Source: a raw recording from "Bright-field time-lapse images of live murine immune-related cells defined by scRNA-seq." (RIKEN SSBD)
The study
Single live mouse cells were filmed in bright field, then isolated by an automated cell picker and profiled by single-cell RNA sequencing, which gave each cell its type. One set covers three cell lines (T cell, leukemia, hematopoietic progenitor); another covers primary blood CD4+ T, CD8+ T and B cells.

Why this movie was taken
It is one recording of many in a collection pairing label-free movies with sequencing-defined cell types; it was not chosen for a particular event and may be uneventful. This cell was assigned to the leukemia line; the three lines were imaged as a mixture (inferred from the file name). No treatment or control is recorded; medium, temperature and substrate are unknown. Single panel, greyscale transmitted light, one focal plane, Nikon Ti2-E, 20x objective. Brightness is optical contrast and depends on focus, not a reporter. 30 frames, 1 min apart, 0 to 29 min. The field is a 32 x 32 µm crop, apparently re-centred on the cell each frame, so travel cannot be read. Frames were enlarged 4x from 100 x 100 px (0.08 µm per pixel as shown), so fine detail is limited; contrast is fixed. No structure is labelled.

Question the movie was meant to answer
What do the outline, size and internal bright-field texture of this cell look like, and do they change, if at all, over 29 min?

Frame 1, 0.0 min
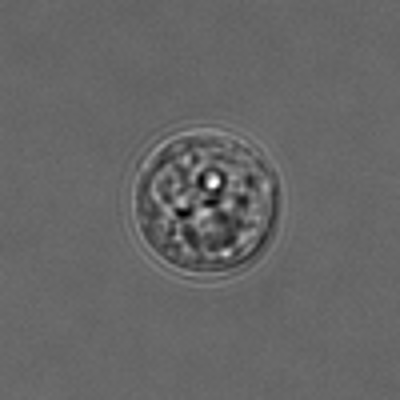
The subject is a single mouse cell that sequencing later assigned to a leukemia line. A blood-lineage cell rounds up when cortical actomyosin tension and internal pressure balance evenly and adhesion is weak. Roundness is this cell's state rather than a fixed trait of the line: two other cells recorded from the same line are elongated, with a knob-like end and broad protrusions, and a third is rounder but still protrudes. Such cells typically carry a large nucleus, with mitochondria, endolysosomes and sometimes lipid droplets packed into the remaining cytoplasm. The recording asks whether outline, size and texture hold steady over 29 min, as a label-free counterpart to the cell's transcriptome.

At the start the cell is rounded and apparently intact, about 11–12 µm across, with a smooth, nearly circular edge and no blebs, uropod or leading protrusion. Its cortex therefore seems to be under even tension, and the cell is not polarised for crawling. The interior is coarsely granular. One round, strongly refracting body of roughly 1–2 µm stands out off-centre, probably a lipid droplet or a dense vesicle, though a vacuole is possible because contrast depends on focus. Smaller dark and bright granules are probably other organelles. I cannot trace a nuclear envelope confidently, so neither nuclear position nor cell-cycle stage can be read; roundness alone does not imply mitosis. Granule movement in later frames would argue for a fluid, possibly active cytoplasm.

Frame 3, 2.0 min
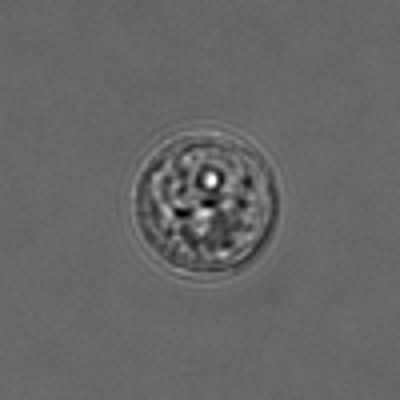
The cell holds its shape while its smaller contents rearrange, so its cortex stays under even tension around a cytoplasm that is not frozen. Over these two minutes the outline remains round, with no bleb or protrusion and no measurable change in diameter. The large refractile body and the few dense bodies near it keep nearly the same spacing, which argues against the whole cell rolling. They are probably caged by cytoskeleton and crowded organelles, or pressed against the nucleus.

The finer granules, especially those in the cytoplasm beside and below the refractile body, change pattern from one minute to the next. Small vesicles and mitochondria can be jostled by thermal motion and by motor-driven forces, and probably both act here. One-minute sampling is too coarse to follow individual granules or separate the two, and a slight focus shift could alter some of this fine texture.

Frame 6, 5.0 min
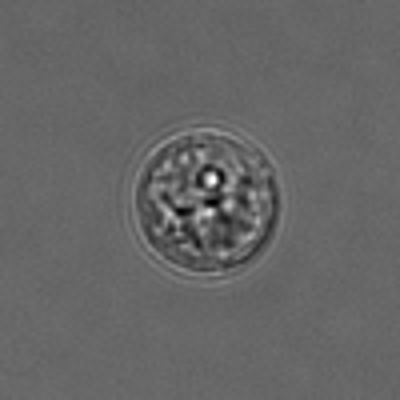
The cell keeps its larger contents anchored while finer material around them continues to rearrange. The refractile body and the two dense bodies beside it hold their arrangement to within a few tenths of a micrometre over three minutes. A micrometre-sized particle in water would diffuse many micrometres in that time, so the cytoplasm is probably restraining these bodies through crowding, cytoskeletal mesh or contact with a larger organelle.

Smaller granules around them, on the side of the leftmost dense body and toward the cortex, change part of their pattern each minute, while roughly nine-tenths of the interior's texture carries over from one minute to the next. By 5 min some appear as short dark streaks, which could be mitochondria or granules momentarily lined up. The refractile body's nearly constant appearance makes a large focus shift less likely to explain this turnover, though small rotations or height changes of organelles remain possible.

The cortex shows no sustained protrusion or size change, so the internal motion is not accompanied by polarisation, blebbing or visible swelling.

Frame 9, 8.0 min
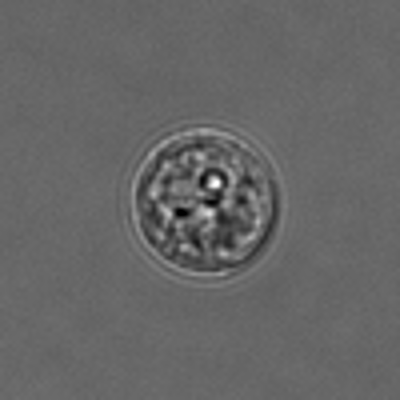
The cell's larger contents are held loosely rather than fixed. The refractile body stays put through 6 min, then steps about 0.4 µm between 6 and 8 min relative to the other dense bodies. It ends about 0.3 µm closer to the dense body beneath it (1.9 to 1.5 µm, centre to centre), so that its dark rim nearly merges with that body. The shift is only about one camera pixel, so it could be local jostling, a motor-driven nudge, or a slight tilt or height change. It fits a yielding cage of cytoskeleton and crowded organelles, and neither fusion nor directed transport can be claimed.

The finer material keeps turning over, most strongly between the refractile body and the nearest side cortex. The tail that ran from the leftmost dense body toward the cortex is gone by 6 min, leaving that body compact. A separate dark streak farther toward the cortex opposite the refractile body stays in the same place through 8 min, so not all small structures are passing. A smoother patch appears between the leftmost dense body and the refractile body by 8 min. Small organelles have probably moved aside or out of focus there; a one-frame patch is too little evidence to call it nucleus or vacuole.

The cortex stays round at the same diameter, still without blebs or polarity.

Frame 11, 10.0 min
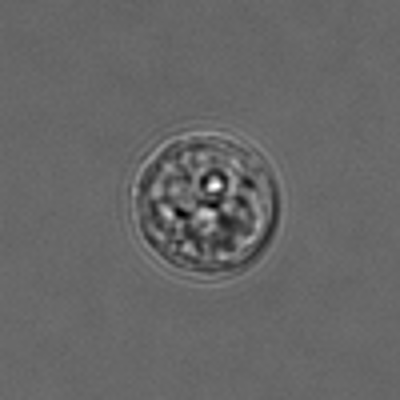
The cell's cortex shows a slight, local departure from even roundness. Along the shoulder of the cell nearest the upper side of the smooth patch, the edge is hinted as flatter at 9 min, and by 10 min it looks nearly straight for about 3–4 µm, while the rest stays rounded with no clear size change. The edge lies only about 0.1 µm inside the arc it followed before, a fraction of a camera pixel, so this is at the limit of what can be read. A local imbalance between actomyosin tension and internal pressure could do this, as could a slight tilt of the cell. No bleb or pseudopod has formed, so this is not yet polarisation, and whether it lasts will matter.

Inside, a thin lighter gap again separates the refractile body's rim from the dense body beneath it, so their apparent merging at 8 min was not fusion. The two nevertheless remain about 1.5 µm apart, so the refractile body has kept its new place rather than sprung back. The smooth patch gains a bright granule by 10 min, so it is probably cytoplasm that organelles move through or above, rather than a clear vacuole. Dense bodies near the opposite cortex sharpen and lengthen, consistent with reorientation or a small height change.

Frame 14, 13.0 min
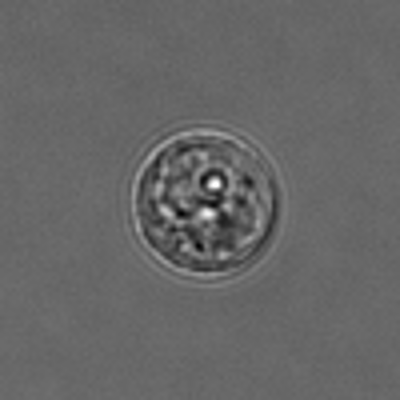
The cell's cortex regains its even roundness, so the slight flattening at 10 min was a brief fluctuation rather than the start of polarisation. The shoulder is still somewhat straight at 11 min, then bows out again by 12–13 min, with no measurable change in diameter and no bleb or protrusion. Actomyosin tension and internal pressure may have re-equilibrated there, but a small tilt of the cell would look similar, and the change is too small to choose between them.

Inside, the refractile body stays in the place it took up by 8–9 min and its neighbouring dense bodies keep their layout, which supports the yielding cage and argues against rolling. Toward the cortex on the far side of these dense bodies, a compact dark body sharpens from 11 min and is strongly contrasted by 13 min. It occupies the spot where a dark streak has lain since about 5 min and which had faded at 10 min, so it is probably the same held organelle turning or coming back into focus, and new formation cannot be inferred. Finer granules around the smooth patch keep rearranging.

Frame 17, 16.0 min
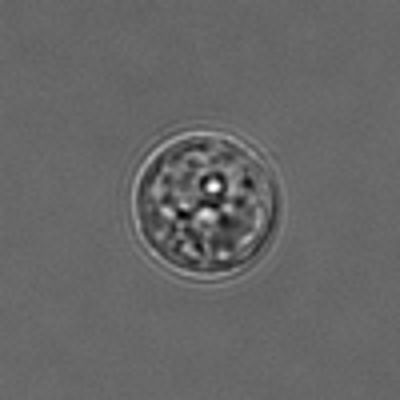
The cell's cortex becomes uneven again, this time along the shoulder beside the refractile body. A small bright point sits on that edge at 14 and 15 min and is gone by 16 min, when the edge there runs straighter for about 3 µm. The point could be a tiny membrane fold or a granule pressed against the cortex. The straightening may be a local tension imbalance or a slight tilt. Diameter shows no measurable change and no bleb or pseudopod grows, so the cell remains unpolarised.

Inside, the refractile body dips about 0.25 µm toward the dense body beneath it between 13 and 15 min, so that the thin gap between them is hard to see, and recovers part of that distance by 16 min. A partial return within a minute fits a loose cage better than transport or fusion. The bright body below them broadens into a dome with a darker core, probably a vesicle turning or changing height. The other dense bodies keep their layout while finer granules rearrange.

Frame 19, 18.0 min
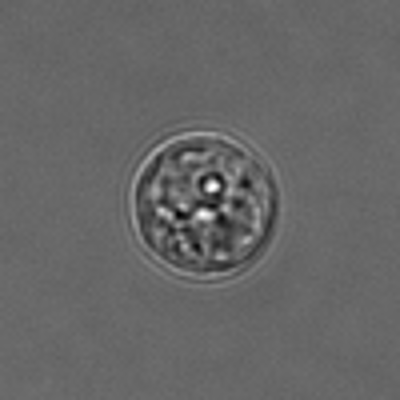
The cell's cortex stays slightly uneven, so the straightened shoulder beside the refractile body lasts longer than a single-frame fluctuation. That edge is still straight at 17 min and at 18 min, when its lower end also looks fainter. Any inward movement is no more than about one camera pixel. A local tension difference that relaxes slowly would fit, but fading of the edge also fits a slight tilt of the cell. Diameter shows no measurable change and no bleb or protrusion appears, so the cell has not polarised.

Inside, the bright body below the refractile one loses its dome and dark core by 17 min and stays a compact oval at 18 min. This quick reversal supports a vesicle turning or changing height rather than growing. The refractile body remains close to the dense body beneath it, and the other dense bodies keep their layout. Finer material still rearranges, notably near the upper cortex, where a faint arc becomes a brighter elongated patch by 18 min, but less of it changes now: about 5–7% of the interior's pattern is replaced per minute, against about 12% in the first two minutes. Organelles are probably being jostled less or held more firmly, although small height changes could contribute.

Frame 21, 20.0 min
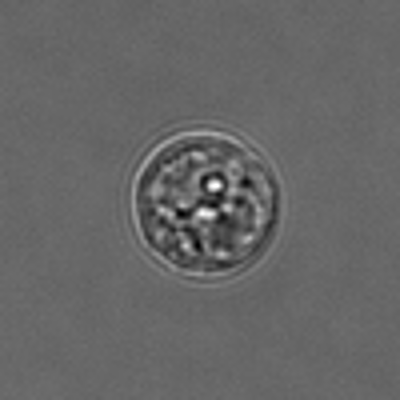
The cell's fine contents are now rearranging much more slowly, while its cortex stays slightly uneven. About 4% of the interior's pattern is replaced per minute, roughly a third of the rate in the first two minutes, although its contrast has not faded. Weaker motor-driven jostling or firmer confinement would do this; a cell that has settled and trembles less is another possibility.

The shoulder beside the refractile body is still straighter than the rest through 20 min, making this departure longer-lived than the one at 10 min, and the cortex diagonally opposite now also runs straighter over about 3 µm. At 19 min a small notch-like irregularity appears where the refractile body's shoulder meets the rounder side, and by 20 min it is smoother. A brief membrane fold or locally uneven cortical tension could produce it, although slight tilt remains possible. Diameter shows no measurable change, and no bleb or protrusion grows.

Inside, the dense bodies keep their layout around the refractile body. The elongated patch near the upper cortex shortens into a compact oval, so it was probably a passing arrangement of organelles. From 19 min a small ring-like feature lies between the refractile body and the shoulder. It could be a vesicle or adjacent granules, and two frames cannot establish that it formed there. A dark streak also lengthens toward the opposite cortex, consistent with organelles lining up or changing height.

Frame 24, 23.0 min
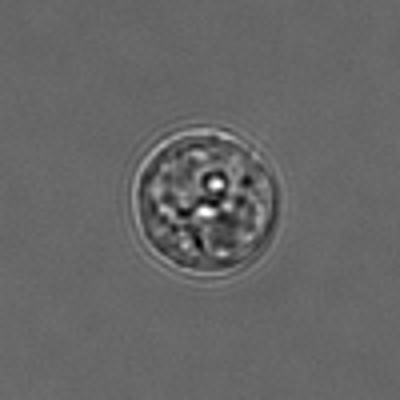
The cell's interior becomes nearly static from minute to minute, while its cortex keeps a local irregularity beside the refractile body. Only about 3–4% of the internal pattern now changes per minute, so the slowing of fine organelles is lasting rather than a single quiet interval.

The shoulder remains straighter through 23 min. From 21 min the rim brightens and thickens at its upper end, and by 22 min a small bright point appears at its lower end and persists, so the two marks sit about 3.5 µm apart. They may be membrane folds gathered where a flatter patch meets rounder cortex, or granules pressed against it. A point like this appeared on this shoulder at 14–15 min, which favours a recurring local feature, though tilt could still contribute. Diameter shows no measurable change, and no bleb or pseudopod forms.

Inside, the dense bodies stay in place around the refractile body. The ring-like feature is visible in every frame, faintly at 23 min, so it is more than single-frame flicker, probably a vesicle or granule cluster. The streak toward the opposite cortex stays in place but separates from the material above it. The bright body below the refractile one reaches its strongest contrast so far, which could mean that it has come into focus, become denser or gathered neighbours.

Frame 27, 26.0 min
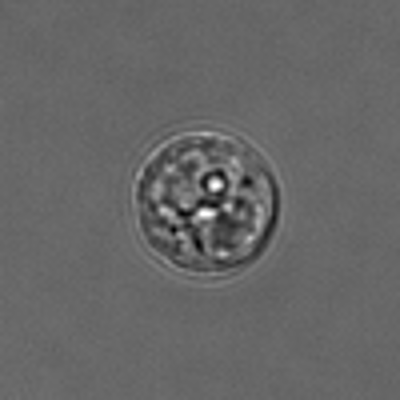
The cell's cortex loses its local marks beside the refractile body, then changes its edge contrast all round within one minute. The bright point on that shoulder spreads into a short smooth line by 24 min and is gone at 25 min, as expected if a small membrane fold flattened or a granule moved off the cortex. At 26 min the rim dims on the upper side while a dark band thickens along the opposite side, starting abruptly below the shoulder. The interior pattern also changes about twice as much in that minute as in the minutes around it. So broad a change, with any edge shift no more than about one camera pixel, fits a slight tilt, height or focus change better than cortical remodelling. No bleb or pseudopod forms.

Inside, the dense bodies keep their layout, so the cell has not rolled appreciably. The thin gap beneath the refractile body is easier to see from 24 min, yet the two bodies stay about 1.5 µm apart, so this is a change in contrast rather than movement. The ring-like feature remains visible at 24 and 25 min and is partly covered by a brighter patch at 26 min, probably a lasting vesicle or granule cluster changing height. Apart from the step at 26 min, fine organelles still rearrange slowly.

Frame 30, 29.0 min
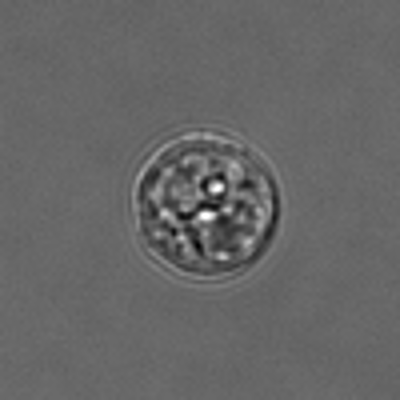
The cell ends the recording rounded, unpolarised and about 11–12 µm across, but with a quieter interior than it began with. The abrupt edge contrast of 26 min softens at 27 min and returns at 28–29 min, so it flickers as a slight tilt, height or focus change would. The refractile body's shoulder remains flatter; its edge lies about 0.3 µm inside its starting position relative to the contents, roughly one camera pixel. The cortex diagonally opposite still runs straight for about 3 µm, and the upper shoulder on the side away from the refractile body is also flatter. Slow tension differences could do this, and no bleb or pseudopod forms.

Inside, the refractile body stays caged. By 29 min its core is oval, as it was briefly at 1, 10 and 15 min, and its dark rim fades on the shoulder side; a droplet or vesicle tilting or changing height would do this, and rupture or content loss cannot be inferred. The ring-like feature keeps its darker centre at 27–28 min and looks filled at 29 min, strengthening the case for a lasting vesicle or granule cluster. Even after the edge contrast fell back to its earlier level, only about 3% of the internal pattern changes per minute, so focus drift alone is an unlikely cause of the quieting.

Over 29 min, this leukemia-line cell combines stable size, anchored large contents and small edge changes with fine organelles that rearrange less and less. In a human T-leukemia line, blocking myosin II makes intracellular features sharper and steadier, and ATP depletion likewise sharpens them (PMC8508806); a similar fall in mechanical activity is possible here but untested. No division or polarised shape change is seen; travel and the cell's health cannot be read.

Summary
A blood-lineage cell stays round when actomyosin tension in its cortex evenly balances internal pressure, while its cytoplasm restrains large bodies more than small ones. This cell, assigned to the leukemia line, stays rounded at about 11–12 µm for 29 min, without blebs, pseudopods or polarity. That is not the rule for its line: two other recorded cells of the line are elongated and protrusive, and a third is rounder but still protrudes.

Its interior quiets. Successive minutes share about 90% of their pattern in the first 5 min and about 96% after 18 min, while internal contrast rises slightly. Motor-driven jostling may weaken, the cytoplasm may confine organelles more firmly, or the cell may settle and tremble less.

The refractile body and the dense bodies keep their layout, so the cell does not roll appreciably. The refractile body steps about 0.4 µm between 6 and 8 min, keeps roughly that place, and dips briefly at 15 min, as expected of a loose, yielding cage of cytoskeleton and crowded organelles.

The cortex departs slightly from roundness. One shoulder looks flatter near 10 min and recovers by 12–13 min, at the limit of resolution. The shoulder beside the refractile body straightens from 16 min and stays flatter to the end, and the cortex diagonally opposite flattens by about 20 min. Abrupt rim changes from 26 min better fit tilt, height or focus.

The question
The movie answers most of it. Outline and size are clear: 0, 8, 16, 20 and 29 min all show a rounded cell about 11–12 µm across, with size changes no larger than about one camera pixel. Edge straightening is visible at 16 and 20 min. Texture is coarsely granular, with one persistent refractile body, a few lasting dense bodies and finer material that changes most in the first minutes and much less later.

What the organelles are, why their motion slows, and nuclear state remain unresolved at this resolution, with one focal plane and 1 min sampling. The few other cells viewed show that shape varies widely within the line, so this round appearance cannot by itself identify leukemia cells.

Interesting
1. Fine rearrangement falls about threefold, from about 12% of the pattern per minute at the start to 3–4% by 22–29 min. It falls in each part of the interior examined and stays low after the rim contrast returns to its earlier level, so focus drift alone is unlikely. In human Jurkat leukemia T cells, blocking myosin II makes intracellular features sharper and steadier, and ATP depletion likewise sharpens them (PMC8508806). The slowing is well supported, its cause is a guess; declining health or a resting state would both fit. ATP and viability reporters, or blebbistatin and energy depletion filmed at seconds per frame, would test it.

2. The refractile body stays within about 0.5 µm of its starting place while nearby granules reshuffle. This could mean size-dependent caging or nuclear contact (restraint likely, cause uncertain). Fast 3D tracking with lipid and nuclear dyes, then actin or microtubule disruption, would test it.

3. The bright body below the refractile one is moderately bright at 0 min and strongly bright and compact by 20–29 min. A vesicle or droplet could be becoming denser, or organelles could be clustering, but height change is at least as likely (low confidence). Quantitative phase z-stacks with lipid and lysosome dyes would separate these.

4. A ring-like patch lies near the straightened shoulder in nearly every frame from 19 to 29 min. It may be a lasting vesicle, and any link to cortical tension is a guess (low confidence). Membrane and actin labels, endocytic tracer uptake and myosin inhibition would test both.

